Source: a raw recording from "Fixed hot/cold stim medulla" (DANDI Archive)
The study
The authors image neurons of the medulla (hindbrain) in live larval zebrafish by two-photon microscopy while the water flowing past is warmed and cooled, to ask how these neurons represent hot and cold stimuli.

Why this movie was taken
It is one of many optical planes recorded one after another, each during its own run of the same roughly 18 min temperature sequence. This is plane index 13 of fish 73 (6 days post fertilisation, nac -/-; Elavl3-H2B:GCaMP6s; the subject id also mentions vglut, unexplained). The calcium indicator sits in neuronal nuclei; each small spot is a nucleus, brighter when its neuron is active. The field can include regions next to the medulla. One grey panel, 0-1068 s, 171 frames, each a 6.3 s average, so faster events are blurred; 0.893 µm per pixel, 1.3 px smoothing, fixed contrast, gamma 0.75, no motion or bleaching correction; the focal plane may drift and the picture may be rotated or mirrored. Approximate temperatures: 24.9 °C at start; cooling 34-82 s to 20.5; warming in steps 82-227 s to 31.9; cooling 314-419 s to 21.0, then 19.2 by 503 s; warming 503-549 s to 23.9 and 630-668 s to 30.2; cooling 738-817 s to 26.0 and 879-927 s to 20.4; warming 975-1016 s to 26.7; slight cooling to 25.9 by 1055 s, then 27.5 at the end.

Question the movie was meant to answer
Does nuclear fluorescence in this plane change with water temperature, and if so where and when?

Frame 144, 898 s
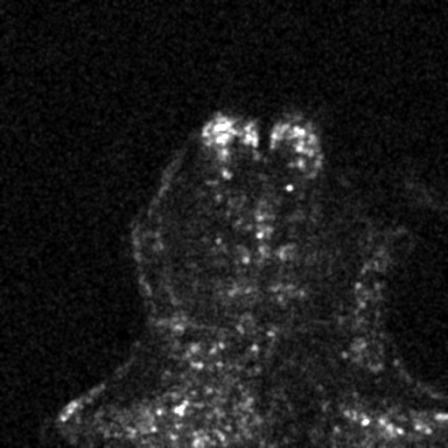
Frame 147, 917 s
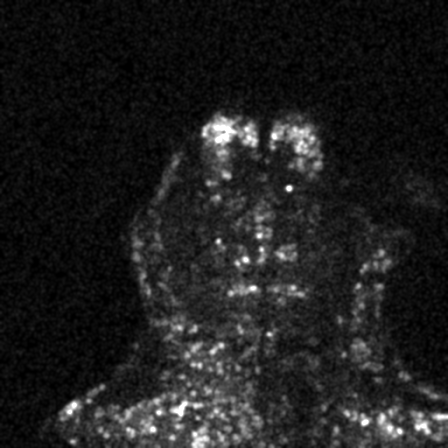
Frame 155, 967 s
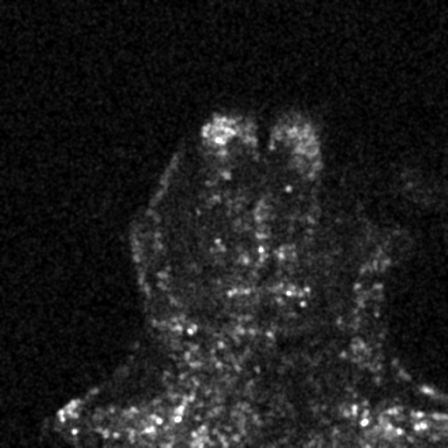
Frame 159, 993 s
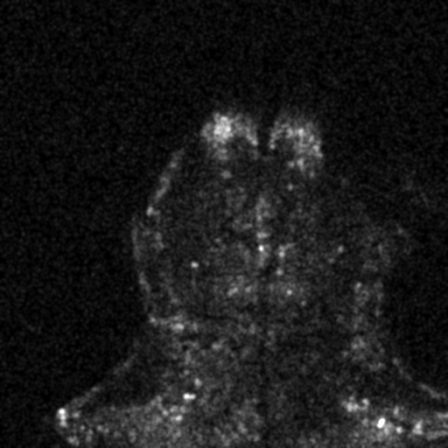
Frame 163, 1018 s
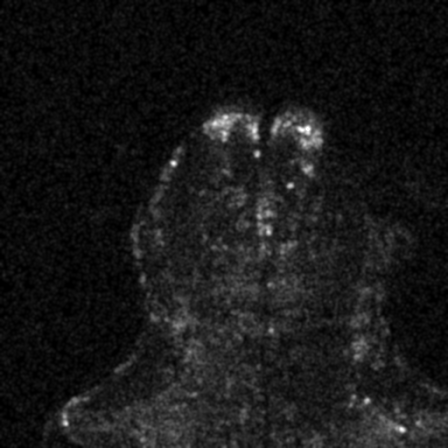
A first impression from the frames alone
Similar slow cooling makes the lobes fade in one case and brighten in another. The lobes fall by about 10% at 823-867 s while the water cools slowly from about 26.0 to 24.3 °C, yet rise by about 15% at 1030-1055 s while it cools by only 1.1 °C. From the listed temperatures, both drifts are roughly 0.03 °C per second. A pure cooling-rate code should not reverse sign. The first drift follows a faster cooling ramp and the second follows warming, so the lobes may signal change relative to recent experience, or rebound when warming stops. This fits their dimming during heating at 630-668 s. Slow calcium decay, swimming and focus shifts are alternatives.

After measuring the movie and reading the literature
Opposite lobe changes need not mean thermal memory
Two bright hindbrain cell clusters in one fish dimmed slightly when cooling slowed and brightened when cooling began, a pattern that ordinary cold-responsive cells could produce, so it does not show that they remember past temperature.

First, what could not be settled. No z-stack or behaviour record exists, no second fish shows these lobes, and no model explains the size of both changes well.

What is seen: in 2 of 2 lobes of one plane the first reader's changes are present, but small. The lobes lose 0.14 (left) and 0.12 (right) of their median between 815-831 and 855-869 s, and gain 0.14 and 0.11 by 1040-1058 s. Flat-temperature variation is about 0.03. The fall is fragile: it rests on a peak frame at left and a brief dip at right, and is gone by 873-886 s. Of 31 bright spots, 12 fall then rise and only 4 do so beyond noise.

The stated paradox does not hold. The cooling rates were 0.027 and 0.041 °C/s, not equal. More importantly, a cell coding cooling rate sets its brightness level by the rate, so brightness changes when the rate changes. Cooling had just slowed in the first epoch, so dimming is expected; it had just begun in the second, so brightening is expected. The rest of the movie agrees: both lobes brighten at 5 of 5 cooling onsets and dim at 3 of 3 fast-to-slow transitions.

Models fitted without these epochs are less decisive. Temperature plus cooling and warming rate gives the right signs in 2 of 2 lobes, with the best training fits, but underpredicts the fall. Rate models with freely chosen long smoothing lose the right lobe's fall, and plane 10's fall is wrong in 2 of 2 lobes. An adapting-reference model does better held-out in 21 of 31 spots, yet gets both signs in 12 against 16, and fails for the right lobe as a whole. So a history-dependent code is neither needed by the argument nor excluded by the data.

Rebound at the end of warming is contradicted: nothing rises between 1010 and 1031 s. Focus remains open. The image moved 1.4 px during the rise; a comparable jump near 578 s changed the lobes by only +0.05 and -0.06, but that is one event, and shift alone fits the left lobe well (R2 0.73).

Elsewhere, plane 10 has the same signs in 2 of 2 lobes, within noise. Cool-activated pixels fall in 4 of 5 and rise in 5 of 5 other movies, cleanly in 3 of 5. The pattern is not special to the lobes.

No source paper was found. The nearest result opened is rate-tracking thermosensory neurons in flies (PMC10624821). What remains is a cold response in lobes that may be inferior olive, an identity inferred from position, in one fish.

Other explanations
(a) Adapting reference temperature, not excluded, about 15%. For: better held-out than the rate model in 21 of 31 spots, though medians are poor for both (0.07 versus 0.18), and both signs are right in 12 of 31 (rate 16). Left lobe held-out R2 0.87. Against: rectified form gives the wrong sign for the right fall (+0.013, held-out R2 -0.38); unrectified form predicts no fall in either lobe (+0.002, +0.001); plane 10 fall wrong in 2 of 2 lobes. It is mathematically close to a slowly decaying rate code.
(b) Rebound when warming stops, about 3%. Left stays 0.79 and right goes 0.93 to 0.90 after warming ends at 1016 s; hot holds recover only 0.03-0.06 over 60-80 s.
(c) Focus or position, about 12% as main cause of the rise. For: shift alone fits the left lobe with R2 0.73 and predicts -0.043/+0.322; image moved 1.4 px during the rise, 0.1 px during the fall. Against: an abrupt 1.03 px jump near 578 s, one event, changed the lobes by +0.047 and -0.064; the rise map resembles the 738-800 s cooling map (r 0.39; plane 10 0.53) more than the image gradient (0.11, 0.17), though cooling maps share the drift. The rise map does not resemble the other main-plane cooling maps (r 0.11, 0.00, -0.10). No z-data exist, so this test cannot be run.
(d) Swimming or spontaneous bursts: no behaviour record, not testable; single-frame jumps at 816 s (left) and 1036 s (right) fit it. About 5%.

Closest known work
Nearest: PMC10624821 (opened, passages). Drosophila thermosensory projection neurons and targets track rate of temperature change independent of absolute temperature; others act as thermometers. Same: rate sensitivity gives responses that depend on the ramp rather than temperature. Differs: fly, electrophysiology, faster changes, responses to heating and cooling. Left as new: only that bright paired caudal lobes in one zebrafish plane brighten with cooling; the history claim is not established.
PMC10883660 (opened, passages): visual responses in larval zebrafish inferior olive. Same: possibly the same structure, by my inference from position. Differs: visual stimuli; thermal, heat, cold and °C returned only a husbandry temperature.
PMC4244806 (opened, passages): nuclear GCaMP3 half-decay about 2 s in culture; H2B-fusion kinetics described as not yet characterised. It suggests that indicator decay alone need not give the 45-120 s fitted smoothing.
PMC10641456 (opened): search terms gave no match, so not used.

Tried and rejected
Temperature-only model: predicts a small rise in both epochs, rejected for the fall. Rebound: not supported. My first claim that a rate model simply predicts both lobes was narrowed: a signed-rate term gives fall then rise at smoothing constants 1-45 s, but with a fall only about one fifth to one ninth of the rise, while the observed sizes are about equal, and the result fails with freer smoothing. Rate plus second derivative: right signs, worse held-out in the right lobe. Plane 8: no usable lobes. Spot correlation of the fall with the preceding cooling step (r -0.79) not used: windows overlap at 815-817 s.

